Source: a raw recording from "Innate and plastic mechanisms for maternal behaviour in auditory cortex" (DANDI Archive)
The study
The authors image calcium in excitatory or inhibitory neurons of the auditory cortex of female mice while playing pure tones, recorded pup distress calls, or calls morphed to be faster or slower. They compare pup-naive virgins with females that have lived with pups, and ask how much of the sensitivity to pup calls is innate and how experience and oxytocin shape it.

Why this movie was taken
It is one of many recordings in the collection. NV37, a C57BL/6 virgin female co-housed with a mother and litter, was tested for retrieval every 12 h and imaged at baseline, at first retrieval and 24 h later; this is the 24 h session. Prototypical calls (those with the most common interval between syllables) were played; sound times are not stored. One grey panel shows in vivo two-photon imaging of a calcium indicator (name not recorded) in excitatory neurons; brighter means higher calcium, which rises with firing. The clip runs 0 to 59.14 s, 232 frames about 0.26 s apart, cut from raw frames 355-588 of 1220. A 3-frame running mean (0.8 s) blurs fast changes. Contrast is fixed, gamma 0.7; motion and bleaching are not corrected. Scale is not recorded; the picture may be rotated or mirrored. The clip was not chosen for its content and may be uneventful.

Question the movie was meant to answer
Which excitatory neurons, if any, change in calcium signal while prototypical pup calls are played, when, and how does this vary between cells?

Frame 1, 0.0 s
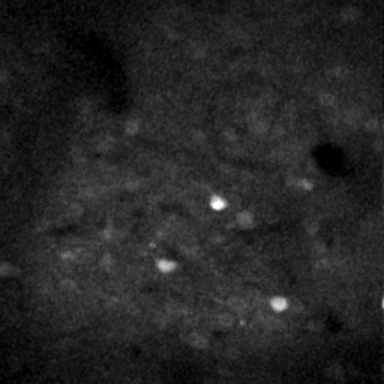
Excitatory neurons of the auditory cortex carry sound information from this patch onward, and each one filmed here holds a calcium indicator. When such a cell fires, voltage-gated channels admit calcium, which the indicator reports within a fraction of a second and which pumps then clear; because the indicator itself lets go of calcium slowly, its signal can fade over a second to several seconds. Excitatory cells in this cortex generally fire sparsely (in awake rats a sound strongly drives under 5% of them at any instant, PMC2214813) and differ in their preferred sounds, partly because local inhibition restrains them. The experiment asks which of them respond to prototypical pup calls a day after this female first retrieved pups, a stage when experience and oxytocin may have reshaped their inputs.

At the start the network looks mostly quiet: most cell bodies are barely brighter than the surrounding mesh of dendrites and axons, as expected of neurons at low resting calcium. Three compact somata stand out strongly, and a dimmer round soma lies beside the uppermost of the three. A bright sliver at the field edge, level with the lower-right soma, is too thin to count as a fourth cell. One frame cannot tell whether the bright cells are firing or constantly bright; their evenly filled bodies could mean heavy indicator expression, indicator in the nucleus, or poor health. Only a rise and decay would show activity. The unlabelled dark gaps are probably blood vessels, which exclude the indicator.

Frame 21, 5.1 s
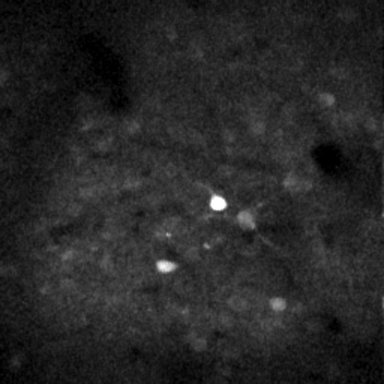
The bright cells are now shown to be active, which argues against the earlier idea that they might be constantly bright. Within the first second the lower-left soma brightens, and so does a neuron above the large round vessel, whose contrast more than triples by 1.0 s before it fades. The lower-left soma then climbs further, peaks at 3.3 s with its dendrites visible, and dims. The uppermost soma fades until about 2.3 s, then jumps by 3.3 s and is still high at 5.1 s, its dendrite standing out too. This fast rise fits a spike burst, with calcium entering through voltage-gated channels in soma and dendrite. The lower-right soma mainly declines, probably clearing calcium from earlier firing; this takes several seconds. By 5.1 s the dim neighbour of the uppermost cell has brightened modestly and its thin processes appear, probably the start of its own response.

Rises and falls in fixed positions argue against focus drift or bleaching. Two onsets nearly coincide, at 0.5 s and again at 2.6-2.8 s, yet each cell follows a different course, so shared input, separate inputs and spontaneous firing all remain possible. Without sound times, none can be called a pup-call response.

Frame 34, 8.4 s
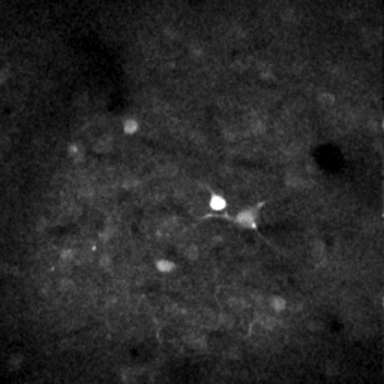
A previously quiet excitatory neuron, beside the lower end of the elongated vessel, now fires. Its soma is barely visible at 5.6 s, appears by 6.1 s, peaks near 6.7 s and then fades, falling by about half in 2 s, the fast-rise, slow-decay course expected when a spike burst admits calcium that is then cleared. Its signal forms a ring, so the indicator is kept out of the nucleus, as in a healthy cell. A smaller soma to its left brightens only at 8.4 s.

The dim neighbour of the uppermost cell fires in two bouts. Its soma and dendrites rise at 5.1-5.6 s, sag until about 7.4 s, then climb higher than before by 8.2-8.4 s, with several dendrites standing out on different sides of the soma. The uppermost soma stays at display maximum, hiding whether it is still firing, while the lower-left soma keeps declining.

Short-lived bright points, probably dendrite segments or axonal boutons, come and go separately. Activity remains sparse and staggered, with no onset shared by many cells that would suggest a common sound drive.

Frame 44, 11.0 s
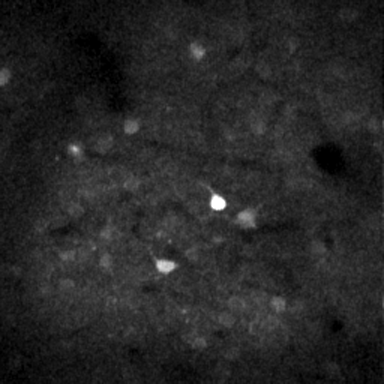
The lower-left neuron fires again: its calcium falls until about 10.2 s, turns upward at 10.5 s and is clearly high by 11.0 s, with a short process now visible. A second burst before the first had fully cleared shows that this cell is repeatedly active. A cell at the left edge also brightens by 11.0 s, as does one near the top that first appeared around 9.0 s. Their rough coincidence could mean shared input, but one overlap, blurred by averaging, may be chance.

The small cell left of the vessel-side neuron peaks near 9.0-9.2 s and then decays. Its bright core in a dim halo could be a process seen end-on, so calling it a soma earlier was too firm.

The dim neighbour of the saturated cell is clearing calcium, its dendrites fading more completely than its soma. Thin processes have more membrane per volume, so pumps probably empty them faster, though a slight focus shift could contribute.

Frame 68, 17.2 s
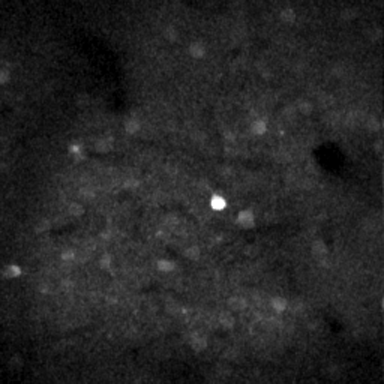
The lower-left neuron now clears the calcium from its second burst: its signal falls steadily from about 12 s to roughly a quarter of its peak contrast by 17.2 s, with no new rise. This decay over several seconds probably combines calcium extrusion with slow indicator unbinding, perhaps prolonged by residual spikes.

Other cells take over. The compact cell left of the vessel-side neuron dims until about 14.1 s, jumps by 15.1 s and fades again, so it is repeatedly active. A soma near the lower-left edge, undetectable at 14.1 s, appears by 15.1 s, dips slightly, then becomes much brighter by 17.2 s, suggesting two bouts of firing. In the same half second a small profile above and left of the large round vessel brightens, and the vessel-side neuron rises slightly. These four onsets between 14.3 and 15.1 s are the tightest group so far and could reflect shared input, but the later courses diverge. A soma left of the large round vessel strengthens later, by 16-17 s.

A thin process at the lower right lights up at 13.1-14.1 s, then fades, probably a dendrite or axon whose soma is out of plane. The saturated soma remains unreadable, though its dendrite has faded by 17.2 s.

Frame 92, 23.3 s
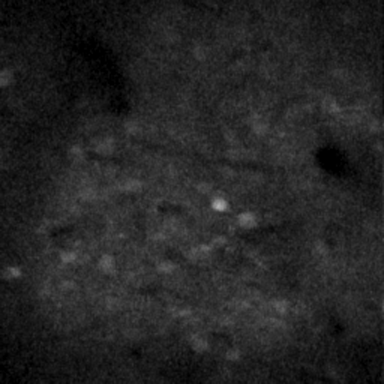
The longest-active neuron is finally clearing its calcium. Parts of its soma drop below display maximum from about 17 s, most of it by 19-20 s, and it keeps dimming to 23.3 s, while its dim neighbour stays nearly steady. Staying high for some 14 s after the 3.3 s jump is too long for one burst, so it probably fired repeatedly before falling quiet.

Other activity is brief. Several profiles above and left of the large round vessel brighten together at about 18 s and mostly fade by 20.2 s. The left one had already risen alone at 15 s, so at least two separate structures are involved, perhaps neighbours sharing input. A thin process below the declining neuron lights up at 20.2 s, with a bright point farther left, and both strengthen at 21.2 s before fading. This matched timing suggests one neurite crossing the plane. A soma near the bottom, with a fine process, rises at the same moment and then dims, and the surrounding neuropil brightens by about a tenth from 18.7 to 20.2 s, which could be summed activity of many thin processes or a slight change of depth. The lower-left edge cell declines after 18.2 s.

At 23.3 s the vessels shift and the tissue softens, so brain movement probably exaggerates the final dimming.

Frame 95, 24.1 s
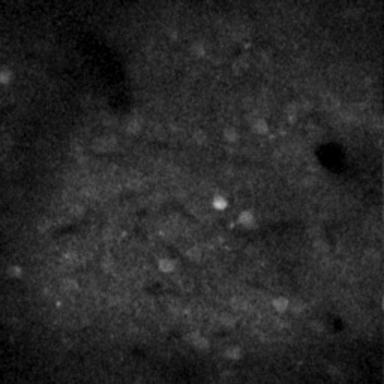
The network's apparent change here is mostly a change in which tissue is being imaged, because the brain is still moving after the shift seen at 23.3 s. Over about 0.8 s, several somata sharpen together: one below and left of the brightest neuron, one farther toward the lower right, and a few in the upper middle. Meanwhile a soma at lower left and patches of neurite fade, and the dark vessel outlines change shape. Calcium cannot alter vessel outlines, so a depth shift explains this joint turnover better than a shared sound response.

The cell below and left of the brightest neuron, probably the twice-active lower-left cell, gains contrast steadily. It could be firing again, but refocusing alone could do this.

The brightest soma stops dimming and holds nearly steady, its neighbour too. It therefore still carries raised calcium, and my earlier description of it falling quiet was too firm, since some of that dimming may have been movement.

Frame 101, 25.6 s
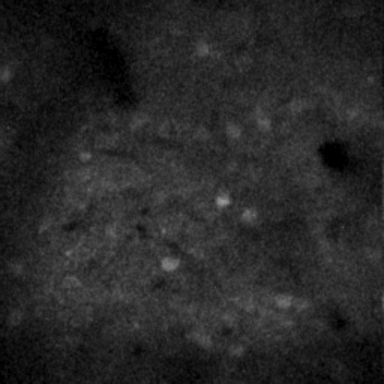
The excitatory neurons show no clear new burst here, and much of the turnover still comes from the brain moving through the imaging plane. The brightest soma dims gradually, and its neighbour fades more modestly. Slow calcium clearance would do this, but both somata also change outline and the whole field slides along with the vessels, by 25.6 s about a third of a soma's width from its resting place, so part of the loss is probably a different slice through the same cells.

The cell below and left of them holds its signal and is, if anything, slightly brighter at 25.6 s. That rules out a uniform loss of light, but without a sharp rise it could reflect sustained calcium or better focus.

The lower-left edge soma fades, as do a nearby bright point and the point beside the brightest cell's neighbour. Meanwhile a small profile appears below the elongated vessel from about 25.1 s. It might be a newly active cell, but may simply have moved into focus.

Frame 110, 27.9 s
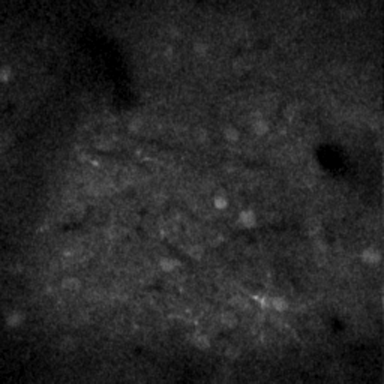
A branching neurite beside the lower-right soma probably takes up calcium now, the first clear candidate for activity since the brain moved. It is indistinct at 26.6 s, emerges at 27.1 s and brightens through 27.6-27.9 s, with finer processes reaching below it. The adjoining soma stays nearly steady, so the branches may belong to a different neuron whose soma lies out of plane; spikes travelling back into dendrites, or local synaptic input, could admit the calcium.

Other thin processes brighten in the same second: a beaded one farther left near the bottom, and two short segments below the elongated vessel. Shared input could link them, but the vessels and somata are still shifting, so a new slice of neuropil may contribute. Two round somata hardly visible before the movement, one at the lower-left edge and one near the right edge, also come up from about 26 s while the field is displaced, so they may have been brought into the plane rather than set firing.

The twice-active lower-left cell fades and changes outline, while the brightest soma keeps dimming and its neighbour brightens slightly. A ring-shaped soma toward the right appears by 26.1 s and blurs after 27.1 s. These mixed changes probably combine calcium clearance with refocusing.

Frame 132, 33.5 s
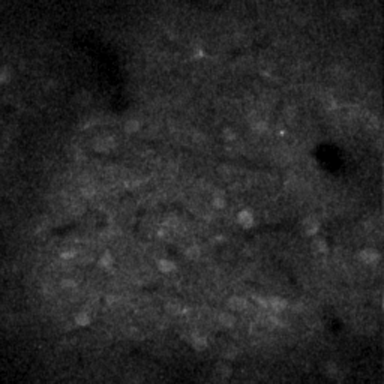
The branching neurite beside the lower-right soma clears only part of its calcium: its signal drops sharply by 28.9 s and levels off at about 40% of its peak from 29.7 s, then rises again modestly at 31.7-32.3 s before fading. The quick first loss fits a brief influx into thin processes, though movement may contribute. A separate short process below that soma is visible at 30.7-31.7 s, then fades.

Around 31.7 s, a ring-shaped soma below the large round vessel emerges, while two cells at the left and one near the right edge also strengthen. They might share excitatory input, but the nearby dark structures also change, so refocusing could reveal them together. A soma at the lower left appears at 28.9 s, weakens, and recovers by 31.2-31.7 s, possibly firing twice.

The once-brightest soma fades almost into the neuropil while its neighbour stays bright, which favours calcium clearance over uniform dimming. At 33.5 s, the twice-active cell strengthens and fine processes appear near the top, candidates for new activity still without a known sound trigger.

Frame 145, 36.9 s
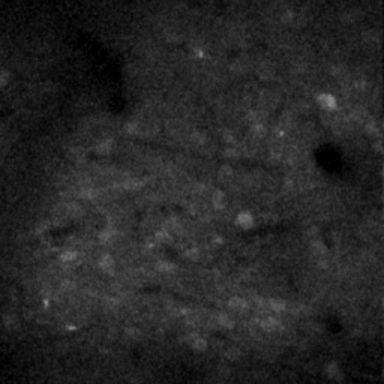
A neuron above the large round vessel has the clearest calcium rise here: its soma emerges at 35.8 s, is bright by 36.4 s and stays high at 36.9 s. The vessel and other somata stay comparatively stable, so a spike burst is more likely than refocusing. A process reaching this spot was visible from 33.5 s but fades as the soma brightens; it may be the cell's own dendrite or a different neurite.

Before that, a neuron at the left becomes active. A process curving around a small dark gap lights up at 34.1 s, and the soma at its base roughly triples in contrast by 34.8 s. The curved process fades over about two seconds while the soma stays raised to 36.4 s, so this is probably one cell's soma and dendrite, with the thin branch clearing first. Beaded fragments light up nearby. A beaded segment farther right follows at 35.3 s, then two compact points at the lower left from 35.8 s. These are probably neurites of other cells, so the sequence gives no evidence of one shared drive.

The twice-active cell fades after 33.5 s, so its strengthening was brief. The right-edge cell loses half its contrast between 32.8 and 34.1 s and reaches background near 37 s. Calcium clearance could do this, but the tissue is also sliding back to its resting place, so movement may have taken it out of the plane.

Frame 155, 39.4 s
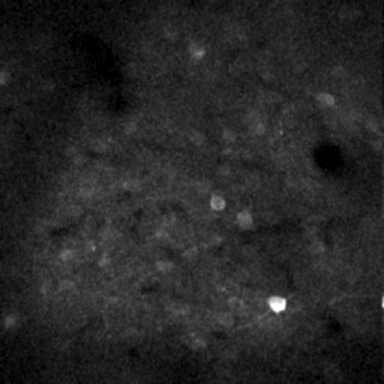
The lower-right neuron fires strongly. Its soma, indistinct at 37.6 s, appears by 38.1 s and climbs to display maximum by 39.4 s. The rise outlasts the 0.8 s averaging, so the cell probably fired a train of spikes rather than one brief burst. Its thin dendrites stand out from 38.7 s, consistent with spikes travelling back into them. The vessels hold their shape, arguing against refocusing. A sliver at the right edge, on the same scan lines as this soma, brightens with it, but it copies the soma throughout the clip and is probably a scanning ghost, so it gives no evidence of a second cell or of shared drive.

A second soma, probably the once-brightest cell reactivating, starts to rise at 39.2 s and is clear at 39.4 s, as a ring with the nucleus dim. It follows the lower-right cell by about a second, and its neighbour does not follow, so even adjacent cells differ.

The neuron above the large round vessel fades, as expected of calcium clearance, which supports the earlier burst reading.

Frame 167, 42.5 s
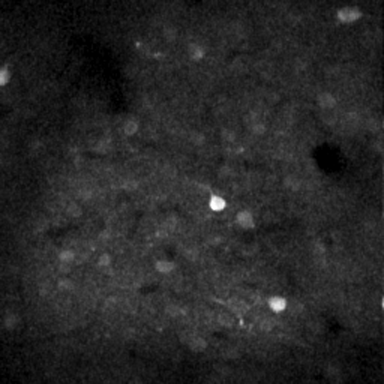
The once-brightest neuron fires in two steps, while the lower-right cell clears its calcium. In the former, the soma brightens to about 40 s, sags until 41.5 s, then climbs toward display maximum by 42.5 s as its dendrite emerges. This fits a second, stronger spike burst adding calcium before the first had cleared, with spikes probably travelling back into the dendrite. Its neighbour ignores the first step but rises by about a quarter during the second, from 42.0 to 42.5 s. With the field nearly still and the brighter cell more than doubling from its 41.5 s low, focus is an unlikely cause of the larger rise; the neighbour's small one could be weak firing.

Two widely separated somata, at the left edge and near the upper-right corner, start rising by about 41.0 s and are bright by 41.5-42.0 s. Beaded neurite segments near the top appear over the same second. Shared input is possible, though brief movement blurs 41.0 s, and the onset cannot be tied to a call.

The lower-right cell's dendrite fades by 41.0 s, before its soma. At 42.5 s neurites beside it light up while the soma dims, supporting the earlier suggestion that nearby branches belong to another neuron.

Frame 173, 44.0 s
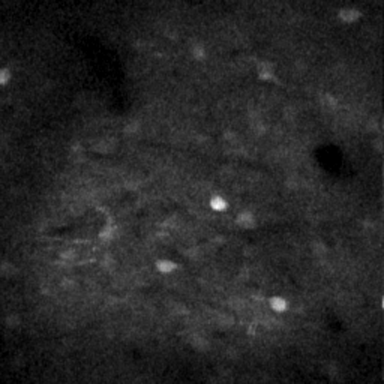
The twice-active neuron, below and left of the brightest cell, probably fires again. Its soma brightens from 42.5 s to a peak near 43.3 s, then eases down. Most of this rise comes while the adjacent dark gap still holds its shape, favouring calcium entry from a brief spike burst over refocusing. The upper-right and left-edge cells dim meanwhile, so it does not join their earlier near-coincident rise.

The brightest neuron loses its dendrite signal by about 43.3 s and its soma then dims slightly, suggesting that the burst has ended and clearance begun. Its neighbour's small rise tops out at 42.8 s and is gone by 43.8 s.

The neuron at the left fires again: from 43.5 s its curved process lights up around the same small gap as at 34.1 s, with the same side strands, and the soma at its base doubles in contrast by 44.0 s. The same soma and branches appearing together twice makes a single active cell likely. A soma with an oblique process also emerges above and left of the large round vessel. Small dark gaps fade and the round vessel changes outline, so a slight depth shift may contribute, and could also explain the turnover of neurites beside the lower-right cell.

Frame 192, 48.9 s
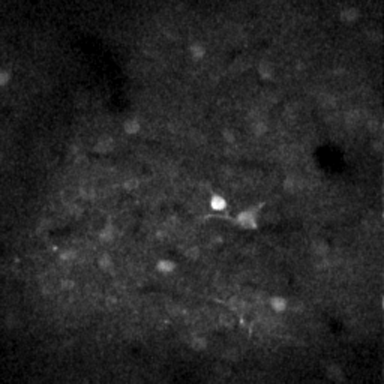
Two adjacent excitatory neurons now fire nearly together. The brightest cell's calcium sags until about 47.4 s, turns upward at 48.1 s and reaches display maximum by 48.9 s. Its neighbour, almost flat since 44 s, gains about two thirds in contrast over the same second, and dendrites light up on both sides of its soma, one curving beneath the brighter cell. Spikes travelling back into these branches probably admit the calcium. The dark round vessel changes little, so refocusing is an unlikely cause. Because the neighbour stayed flat at 39-40 s and rose only weakly at 42.5 s, any shared input probably recruits it only sometimes, and no call can be tied to this event.

Before that, three other neurons are active within about a second. The left neuron's soma keeps rising to 44.5-44.8 s with its curved dendrite at full contrast, then decays. The twice-active cell fires much harder than at 43.3 s: soma and dendrite jump by 44.8 s and stay high at 45.6 s. The dendrite is gone by 46.6 s while the soma declines more slowly, again fitting faster clearance from thin processes. The vessel-side neuron rises in two steps, at 44.8-45.3 s and to a higher peak at 46.3 s, then fades.

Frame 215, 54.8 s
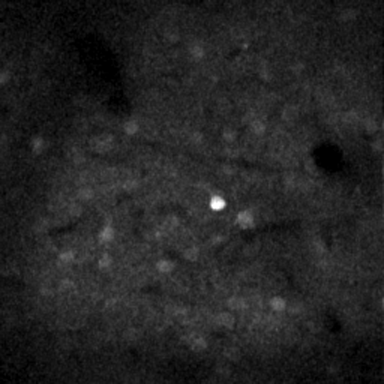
The two neighbours that rose together at 48.9 s now part ways, so any shared drive was brief. The dimmer one clears its calcium: its dendrites are faint by 49.9 s and gone by 50.9 s, while its soma declines more slowly. The brightest soma sags only slightly before rising again at 50.4-50.9 s, and its upper dendrite is still visible at 50.9 and 52.7 s, suggesting continued firing; by 54.8 s it has begun to ease.

Three other neurons become active. The vessel-side neuron fires again, its contrast more than doubling between 50.2 and 50.9 s. The twice-active cell gains a bright process beneath its soma at 49.9-50.9 s, with little added soma signal, so a few spikes or local synaptic input to that dendrite could explain it. The left neuron fires a third time: its soma brightens from 50.4 s to 51.5 s and again to about 53 s, with the curved dendrite seen at 34 and 44 s rising from it, then fades slowly.

Beaded points near the top and a long thin neurite below the large round vessel light up around 53.8 s, and a soma near the left edge appears. A few onsets cluster near 50.5 s and the rest are scattered, so again no drive common to most cells is seen.

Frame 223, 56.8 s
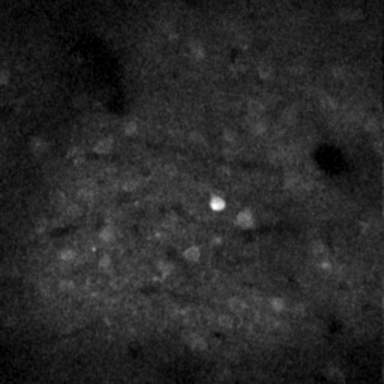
The brightest neuron clears some calcium and then starts to fire again: its soma loses about a quarter of its contrast between 54.8 and 56.3 s, then turns upward by 56.8 s, while its neighbour stays nearly steady. The soma to the left of the twice-active cell continues its slow decline after the burst near 53 s and levels off by 56.3 s, and the left-edge soma that had just appeared fades.

Most of the sharper turnover after 56.1 s is less secure. The twice-active soma blurs and dims while the ring-shaped soma just to its right gains a crisp outline by 56.6 s. The tissue shifts slightly and the large round vessel changes outline over the same interval, so a small depth shift explains this exchange better than one cell falling silent as the other fires. A short process beneath the twice-active soma reappears with it, so my reading of a similar process at 49.9-50.9 s as dendritic activity is less certain.

A bright spot below and right of the brightest neuron's neighbour, clear by 56.6 s, might be a neurite taking up calcium, but refocusing could also reveal it.

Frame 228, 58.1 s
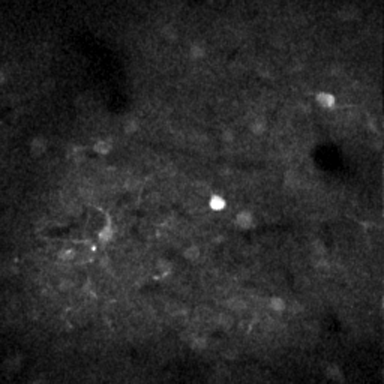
The excitatory neuron above the large round vessel fires, and its rise is the most secure event here. Its soma and an attached side process emerge at 57.1 s. The soma keeps climbing to 58.1 s while the process dims, suggesting that sustained firing loads the soma as the thin process begins clearing. This visible connection makes the process seen before the 36 s burst more likely to be this cell's own dendrite.

At the left, the repeatedly active soma more than doubles in contrast from 56.8 to 58.1 s, and its curved dendrite is distinct by 57.6 s, alongside a bright point and finer neurites. The brightest neuron continues its climb to display maximum by about 57.3-57.6 s. Its neighbour does not join.

The neuropil itself brightens widely, by about 10-25% since 54.9 s and most around the left cell, while some somata hardly change. That unevenness argues against a simple change in illumination and could mean many thin processes active together. The near-coincident onsets could thus reflect shared input, but the ring-shaped soma blurs again, so refocusing probably contributes. No call can be linked to them.

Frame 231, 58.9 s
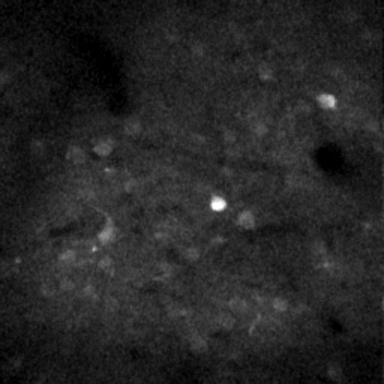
The thin processes that lit up together on the left now lose their signal together, while the larger somata hold theirs better. The left soma's curved dendrite dims from 58.4 s, the finer neurites nearby nearly vanish by 58.6 s, and the adjacent bright point weakens, yet the soma itself loses only about a fifth of its contrast. Fast calcium clearance from thin branches would do this. However, the short process beneath the twice-active cell fades in the same half second, the neuropil dims across the whole field, the tissue slides slightly, and a small dark gap at the lower right sharpens, so a depth shift probably carries many of these processes out of the plane. That weakens the case for shared input at 57 s.

The neuron above the large round vessel stays high after its side process disappears, and the brightest neuron eases slightly from its peak. A faint soma near the top, in the place of the one with an oblique process at 44 s, and a bright point at the left appear by 58.9 s, too late to judge as firing. Activity stays sparse and cell-specific and cannot be assigned to pup calls.

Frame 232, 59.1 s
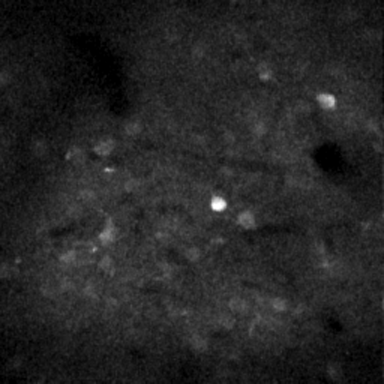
A thin neurite at the left, just below a pair of faint somata, is probably still gaining calcium: the bright point noted at 58.9 s strengthens by more than half and lengthens into a short segment within a quarter second. That shape suits a stretch of dendrite or axon better than a single bouton, though a process tilting into the plane would look the same. The soma near the top keeps brightening, mostly at its lower edge, and has about doubled in contrast since 58.6 s. This may be the start of another burst in the cell active at 44 s, but the clip ends before a peak or decay can confirm it.

The left soma's curved dendrite continues to fade to a few fragments while its soma dims only slightly. Faster clearance from thin branches fits, but the round vessel and the small dark gap at the lower right also change outline, so movement remains a rival explanation.

The neuron above the large round vessel stays high, the brightest neuron eases slightly further, and the latter's neighbour changes little, so this last step shows no network-wide response.

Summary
Excitatory neurons in the auditory cortex admit calcium when they spike and then clear it, and the indicator follows this with a slow decay over one to several seconds. Over 59 s, a small, changing minority of cells was clearly active, and several fired repeatedly. Three somata were bright at the start. The brightest cell jumped by 3.3 s, stayed at display maximum until about 17 s, had almost faded into the neuropil by 33.5-36.9 s, then fired again from 39.2 s and ended high. The cell below and left of it rose by 1-3 s, near 11 s, at 43.3 s, and most strongly after that at 44.8 s. The lower-right cell rose at 38.1-39.4 s, and the neuron above the large round vessel at 0.5-1.0, 35.8 and 57.1 s. A neuron at the left, known by its curved dendrite, fired at 34, 44, 51-53 and 57 s. At 48.9 s the brightest cell and its neighbour rose together, with the neighbour's dendrites visible, then diverged. Thin processes usually lost signal before somata. Brain movement, especially around 23-33 and 56-59 s, makes many fainter changes uncertain.

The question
The movie answers this partly. It shows which neurons changed and when, but not whether pup calls drove them, because sound times are missing. The clearest rises are the brightest cell (2.8-3.3, 39.2-42.5 and 48.1-48.9 s), the lower-left cell (11.0, 43.3 and 44.8 s), the vessel-side neuron (6.1-6.7, 44.8-46.3 and 50.4-50.9 s), the lower-right cell (38.1-39.4 s), the neighbour of the brightest cell (5.1-5.6, 7.9-8.4 and 48.4-48.9 s), the left neuron (34, 44 and 57 s) and the neuron above the round vessel (35.8-36.9 and 57.1-58.1 s). Cells differed in onset, duration and repetition, and many faint somata showed no secure rise; in other mice, under typical population-imaging conditions, most events of one or two spikes go undetected (PMC8060029), so such cells need not be silent. Groups of two to four onsets fell near 0.5, 10.5-11, 14.6, 41-42, 44-45, 48, 50.5 and 57 s, but the 54 onsets of 22 cells cluster no more than randomly shifted ones would. The bright slivers at the right edge copy cells on the same scan lines and are probably ghosts, so they were not counted. Spontaneous firing could explain everything seen, and one session cannot show effects of experience.

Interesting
1. The brightest neuron holds raised calcium for many seconds. It may fire in long trains or clear calcium slowly, though heavy indicator expression or poor health could contribute. In mice trained on a sound, about 5% of layer 2/3 auditory neurons answer it with prolonged bursts (PMC7459331), but nothing here ties this cell to a sound. The long elevation is fairly certain; its cause is not. Targeted cell-attached recording during imaging would separate spiking from slow clearance.

2. This cell and its neighbour rise together at 48.1-48.9 s, and weakly at 42.5 s, but the neighbour ignores the rises at 39 and 57 s. Shared input may recruit both only sometimes, or the overlap may be chance. Confidence is low. Correlating the pair over the full recording, against time-shifted traces and known sound times, would test this.

3. Dendrites of several cells lose signal before their somata. In the neighbour after 8.4 s, the dendrites lose half their signal in 1.1-1.6 s and the soma in about 2.6 s. High membrane area per volume could speed clearance there, and slower somatic kinetics are known from layer 5 neurons of visual cortex (PMC6974354). Confidence is moderate, since small depth shifts can also hide thin processes. Fast volumetric imaging with a calcium-insensitive marker would separate the two.

